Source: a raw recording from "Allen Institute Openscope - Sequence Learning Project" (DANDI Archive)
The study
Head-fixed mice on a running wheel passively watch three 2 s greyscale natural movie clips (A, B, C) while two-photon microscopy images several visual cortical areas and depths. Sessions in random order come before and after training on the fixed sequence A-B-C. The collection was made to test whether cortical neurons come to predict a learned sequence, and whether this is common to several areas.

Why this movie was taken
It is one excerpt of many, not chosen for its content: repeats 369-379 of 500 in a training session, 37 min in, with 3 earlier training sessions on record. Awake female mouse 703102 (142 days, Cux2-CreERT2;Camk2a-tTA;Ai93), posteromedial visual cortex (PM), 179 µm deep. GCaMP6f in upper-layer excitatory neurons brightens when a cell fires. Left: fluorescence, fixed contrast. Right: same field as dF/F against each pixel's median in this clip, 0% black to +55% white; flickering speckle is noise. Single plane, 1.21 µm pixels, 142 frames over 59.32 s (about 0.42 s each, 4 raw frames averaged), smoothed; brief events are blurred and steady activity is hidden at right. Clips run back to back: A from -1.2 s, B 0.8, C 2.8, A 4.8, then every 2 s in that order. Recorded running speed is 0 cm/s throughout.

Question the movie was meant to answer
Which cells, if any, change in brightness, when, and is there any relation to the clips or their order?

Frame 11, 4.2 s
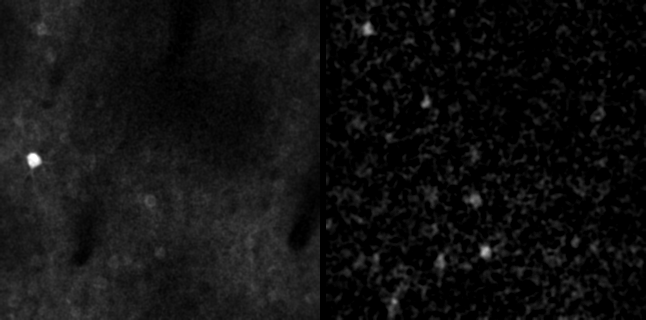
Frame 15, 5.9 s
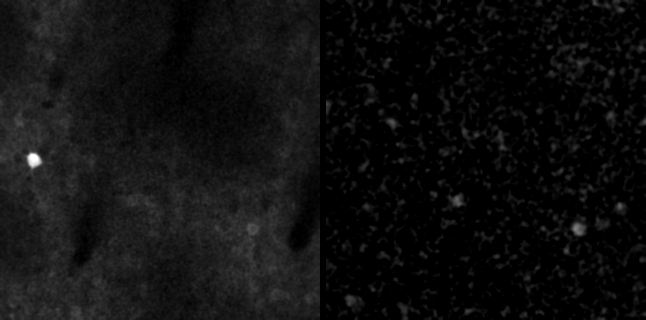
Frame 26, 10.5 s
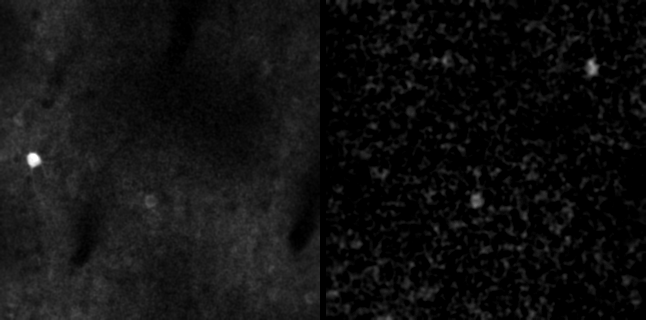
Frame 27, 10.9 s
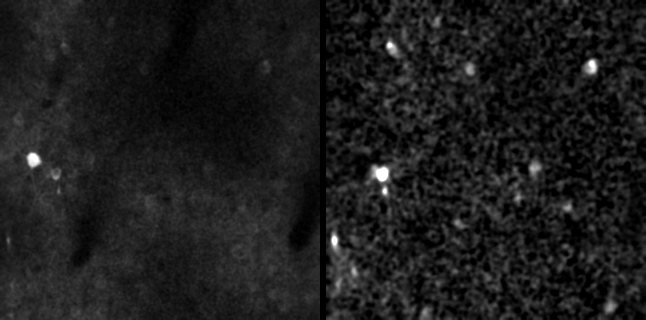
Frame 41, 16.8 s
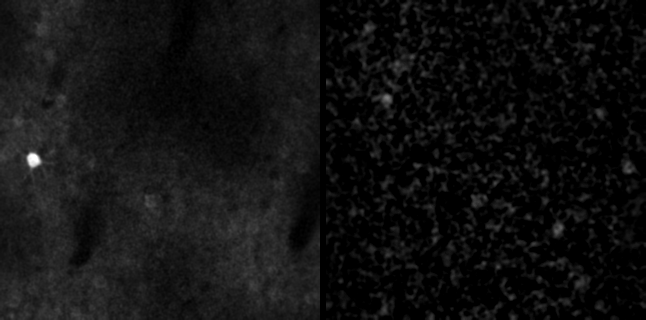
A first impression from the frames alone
A second C-locked neuron shares the first one's timing but not its gain. Seen in the kymograph: a second site brightens with the main C-locked neuron in most or all showings of C, and shares its double peak in at least the first and third (about 3.4/4.2 and 15.5/16.4 s). Its amplitude follows another course: clear at 3.4 s when the main neuron is weak, weak near 9.3, 27.3 and 33.5 s when the main neuron is very strong, and still visible at 45-57 s after the main neuron has dropped. Both peak high near 21.5 s. Inference: the timing comes from shared visual drive, but each cell's gain is set locally. One global arousal gain, or loss of signal common to the plane, would not easily give this.

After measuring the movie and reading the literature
Two clip-C neurons share timing, not response size
In one mouse, two visual neurons about 50 µm apart both respond to the same movie clip (30 and 25 of 31 showings over three sessions), but how strongly one responds only weakly predicts how strongly the other does, which looks like ordinary trial-to-trial variability.

Two tests the claim needs could not be run: the amplitude relation over all 500 showings, and its relation to pupil and depth. What follows rests on one pair of cells in one mouse and 31 showings of clip C.

The fainter cell is real. It lies 51 µm from the main cell; the kymograph line only grazes it, so I measured whole patches with neuropil subtracted. In this excerpt the main cell exceeds baseline in 10 of 10 showings and the fainter in 8 of 10, at zero lag. Ring controls, motion estimates and a two-signal regression argue against spill-over, movement or a dendrite, although a short process does leave the main cell towards the site.

Response sizes differ. Peaks are 113% and 7% on the second showing, 26% and 27% on the tenth. Measurement noise cannot explain this. But the correlation in the excerpt is 0.4-0.5, and 0.77 without those two showings. The reader's statement that the second cell is weak at 27 and 33 s is overstated.

The same two cells, found by local image matching, prefer C in two other sessions, one in random order before training. Learned order is therefore not required. Amplitude correlations there are 0.06 and 0.05; pooled, 0.19, with an interval of -0.12 to 0.45. In those sessions noise and some clipped pixels of the main cell weaken the measurement.

Shared coarse timing is well supported. A local gain is untested. Independent count variation gives the same picture, and shared gain plus count noise fits if one event is about 5% dF/F. Evidence for some shared gain exists: both cells correlate 0.56-0.59 with two other C cells here, and 4 of 13 same-clip groups across movies exceed shuffle.

Could the processing have made it? Averaging four raw frames makes timing finer than 0.42 s unreadable. Frame phase shifts between showings and correlates 0.51 with the second cell's size, but integrals that allow for phase give the same correlation (0.42). Excerpting to ten showings lets two of them carry the mismatch. The left panel, used for all traces, is not clipped at either cell here.

The matched double peak is unsettled. The phase-corrected match is p 0.005 here, 0.04 and 0.35 elsewhere, depends on smoothing, and in one session is as strong with other cells.

The record reports none of this and I found no paper from it. The nearest opened paper, PMC8397750, already shows precise timing with variable rate for repeated movies in V1; noise correlations in PM are also known. Only the single PM example remains. I rate it ordinary.

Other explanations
1. One shared gain plus spike-count noise. Not excluded. With events of 1.5 % window-mean dF/F it fails (p 0.002); at 3 % p 0.08; at 5 % it fits, p 0.32. Event size unknown. About 50% that a shared gain contributes materially here; this overlaps the main account.

2. Cell-specific slow gain. Main cell lag-1 0.47, p 0.025; second -0.02. Ten points, uncorrected for several tests. About 12%.

3. Dendrite of the main cell or optical/neuropil spread. Against: showing 2 (113 vs 7 % peaks) and 10 (26 vs 27 %), ring control, two-signal regression. For: a short process leaves the main cell toward the site and main-regression leaves a speck there. About 5%.

4. Motion or z shift. Against: a check. About 3%.

5. Sampling phase. The 6 s cycle is 14.26 frames. Phase correlates 0.51 with the second cell's amplitude and -0.24 with the main's (n=10), so it may add some mismatch in this excerpt. Interpolated integrals give the same r (0.42), and phase relations are at most 0.17 in the other two sessions. Contributing, not sufficient.

6. Shared eye movement or screen timing behind the matched double peak. Untested; no pupil data.

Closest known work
Nearest: PMC8397750 (opened, passages). Mouse V1 neurons seeing repeated natural movies have episodes precise in time but variable in rate; episodes of different neurons overlap. Same: stable timing, unstable amplitude. Differs: V1, chiefly week-to-week, population-wide. Left as new: only that one pair in PM shows it showing by showing.

PMC4534383 (opened, passages): shared multiplicative and additive gain plus private count noise, contrasted with the private-gain model of Goris et al. 2014. Same question. Differs: spike recordings, populations.

PMC13012721 (opened, passages): noise correlations within and between mouse V1 and higher areas including PM, about -0.2 to 0.6 with small positive means. Same: PM, L2/3. Differs: drifting gratings in the passages read, 1 s bins, over a million pairs.

PMC4725109 (opened, passages): noise correlations in anaesthetized cat V1, including natural movies. Differs: species, anaesthesia.

PMC10956720 (abstract only): awake mouse two-photon; neurons' deviations from the population response are spatially correlated.

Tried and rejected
- Could not be run: all 500 showings, native ~10 Hz traces, pupil, z position record.
- Motion, z shift, spatial spread: judged unlikely.
- Fixed amplitude ratio without count noise: rejected; with count noise not excluded.
- Learned order as the required source of C locking: rejected for this pair.
- Simple shape matching (p 0.0004): not trusted, as sampling phase is shared; redone in checks, smoothing-dependent.
- Excluding C shown directly after C in rec_16015694: r -0.11, n=8.
- Plane-wide gain test: too few same-clip cells; mean r above shuffle in 4 of 13 groups, first-component excess in 3 (main C 0.48/0.47, V1 B 0.66/0.65, rec_16015710 C 0.44/0.42).
- First field-overview plot failed on a script error, redone in a check.

